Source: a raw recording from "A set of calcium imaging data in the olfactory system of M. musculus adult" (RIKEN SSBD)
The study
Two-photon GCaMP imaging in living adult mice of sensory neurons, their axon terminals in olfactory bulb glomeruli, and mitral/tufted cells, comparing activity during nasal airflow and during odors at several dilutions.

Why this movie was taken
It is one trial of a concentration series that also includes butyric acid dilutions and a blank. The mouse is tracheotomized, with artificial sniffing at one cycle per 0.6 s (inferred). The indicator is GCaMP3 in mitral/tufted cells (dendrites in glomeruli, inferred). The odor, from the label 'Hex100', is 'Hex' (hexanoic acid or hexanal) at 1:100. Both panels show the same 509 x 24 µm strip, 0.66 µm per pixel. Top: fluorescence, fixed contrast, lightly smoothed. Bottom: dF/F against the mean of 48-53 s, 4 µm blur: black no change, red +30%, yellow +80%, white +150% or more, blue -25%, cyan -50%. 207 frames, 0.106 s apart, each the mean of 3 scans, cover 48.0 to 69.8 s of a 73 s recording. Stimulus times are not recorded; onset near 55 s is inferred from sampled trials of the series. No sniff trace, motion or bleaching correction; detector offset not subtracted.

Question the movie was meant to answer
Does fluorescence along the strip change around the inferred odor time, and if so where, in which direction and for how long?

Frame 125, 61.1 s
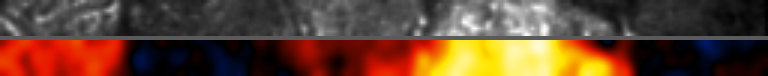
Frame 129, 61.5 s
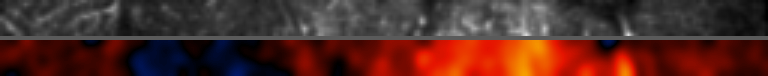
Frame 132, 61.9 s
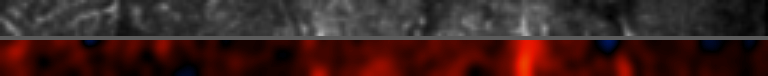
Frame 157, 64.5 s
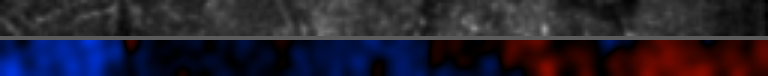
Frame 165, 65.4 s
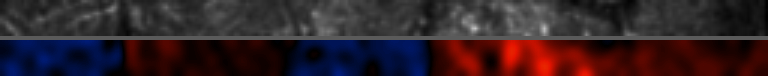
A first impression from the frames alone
The core skips one sniff pulse as odor drive ends, then pulses again. Core peaks come every 0.6 s up to 61.1 s. At the next expected peak, near 61.7 s, calcium keeps falling, to about 13% above baseline at 62.1 s. Pulses then return at 62.4, 62.9, 63.6 and 64.2 s, the first reaching 38% in the farther half. If odor simply washed out, successive pulses should shrink steadily without one being absent. A brief inhibition at offset, a pause in the sensory neurons, or an airflow change at valve closure followed by residual odor could cause the gap (inference). The dF/F fall from a high plateau could also hide a small pulse.

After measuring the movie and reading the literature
Odor-driven patch misses one sniff after odor
In one trial, the brightest patch of the smell map shows no detectable response to the first full sniff after the odor ends, while four other parts of the strip do respond, and it then pulses with every sniff again; why is not known.

The boldest claim kept is narrow. In 1 of 1 Hex trial, the strongly driven core has no normal-sized pulse at one sniff after odor, while 4 of 4 other regions respond to that sniff.

Measurements that cut against a wider claim come first. The same core does not skip a pulse in either of the two butyric acid trials that drive it; its first pulse is only reduced. A gap in the left region survives both ways of detrending in 1 of 3 butyric acid trials, not 3 of 3 as I first wrote. With quadratic detrending the Hex gap itself holds 0.072, about half the next pulse, so it may not be empty. No odor or flow record exists to test the cause.

What is seen: the core peaks once per 0.598 s sniff up to 61.12 s, falls without a bump to about +10% at 62.07 s, and peaks again at 62.39, 62.92, 63.56 and 64.19 s. Deconvolved sniff-locked input is 0.18-0.26 before, -0.004 in the gap and 0.151 after, for decay times from 0.15 to 0.5 s. A template fit gives 0.0 +/- 0.14 of the following pulses, and planted pulses are recovered. A pulse under about 30%, which is the size of an ordinary airflow response, could remain. In 33 of 36 small blocks the gap is smaller than the following pulses. Motion, repeated frames and saturation do not explain it, and three-scan averaging treats every sniff alike.

What this settles: an interrupted sniff, the first reader's refuting case, is unlikely, because other regions pulse on time. What it does not settle: those neighbours were weakly or not odor-driven, so they show that air moved, not that odor was there. A one-sniff dip of odor as the valve closed, followed by residual odor, fits almost as well (40%) as a pause of the strongly excited region (45%). The near-odor phase of the returning pulses suits residual odor. Sensory-neuron adaptation, mitral/tufted afterhyperpolarization and inhibition are untested alternatives within the pause.

The source paper was not found. The nearest paper opened, PMC13066794, reports offset patterns in mitral/tufted glomeruli over seconds. A single skipped sniff followed by return was not in the passages read. What is left as new is that event in one trial, without a cause.

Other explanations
1) Odor at the nose is low for one sniff as the valve closes, then residual odor returns (about 40%). For: returning pulses have near-odor phase (0.21 s; odor 0.15, pre-odor 0.42); a weak, reduced first pulse in several trials could share a delivery cause; an airflow-sized pulse in the gap is not excluded. Against: the core in Bua8100 keeps a sizeable first pulse (0.13-0.19), though trials may differ in residual odor and sensitivity. Cannot be separated from the pause without a concentration record.
2) Slow or nonlinear GCaMP3 decay, or the sharp fall distorting the fit (about 10%). Against: tau scan, planted pulses. For: quadratic detrend leaves 0.072.
3) Interrupted sniff or lost airflow (under 5%): 4 of 4 other regions pulse. A flow change of smaller size remains possible; columns 650-720 step up near offset in the odor trials.
4) Motion, repeated frames, saturation, display scaling (about 1%): measured, negative.

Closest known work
Nearest opened: PMC13066794 (passages read): mitral/tufted glomerular calcium in awake mice; ON and OFF patterns anticorrelated, suggested release from inhibition. Same: activity reorganizes at offset. Differs: patterns over seconds; no single skipped sniff in the passages read. Left as new: one skipped sniff followed by return, in one trial, cause unknown.
PMC6397952 (passages read): mitral/tufted spikes signal concentration decrements on a single-sniff scale; no skip and return seen in the passages read.
PMC8059884 (passages read): suppression in mitral/tufted cells mostly accompanies reduced glutamate input; bears on mechanism.
PMC3578271 (passages read): juxtaglomerular OFF responses, a possible inhibitory source.
PMC3610170 (passages read): glomerular responses modelled sniff by sniff; apparent offset responses can come from sniff changes.
PMC7198493 and PMC4463813 (abstracts only, not opened): receptor-neuron silencing; mitral afterhyperpolarization.

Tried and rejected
Rejected explanations: interrupted sniff; motion and duplicate frames; a normal hidden pulse above about 30%.
Rejected claims of my own: (a) loss of the ordinary airflow pulse. The fixed-phase test used the wrong phase for it. A fit at its own phase gave -0.46 +/- 0.31 of its size at tau 0.25 s, which disfavours a full airflow pulse, but that fit is poorly constrained, its planted pulse is recovered only as a shift, and the quadratic free-phase amplitude disagrees. (b) Recurrence in 3 of 3 butyric acid trials: only 1 of 3 survives both detrends. (c) One region pausing while another pulses in Bua8100: the left region's pause there depends on the detrend.
Averaging and excerpting: each frame averages 3 scans (about 5.6 frames per sniff), which blurs but cannot delete a normal pulse, and the same averaging shows the other pulses. Display gamma was inverted; smoothing and 8-bit depth do not act on one sniff only. Column averaging could mix cells, but 33 of 36 blocks agree in direction.

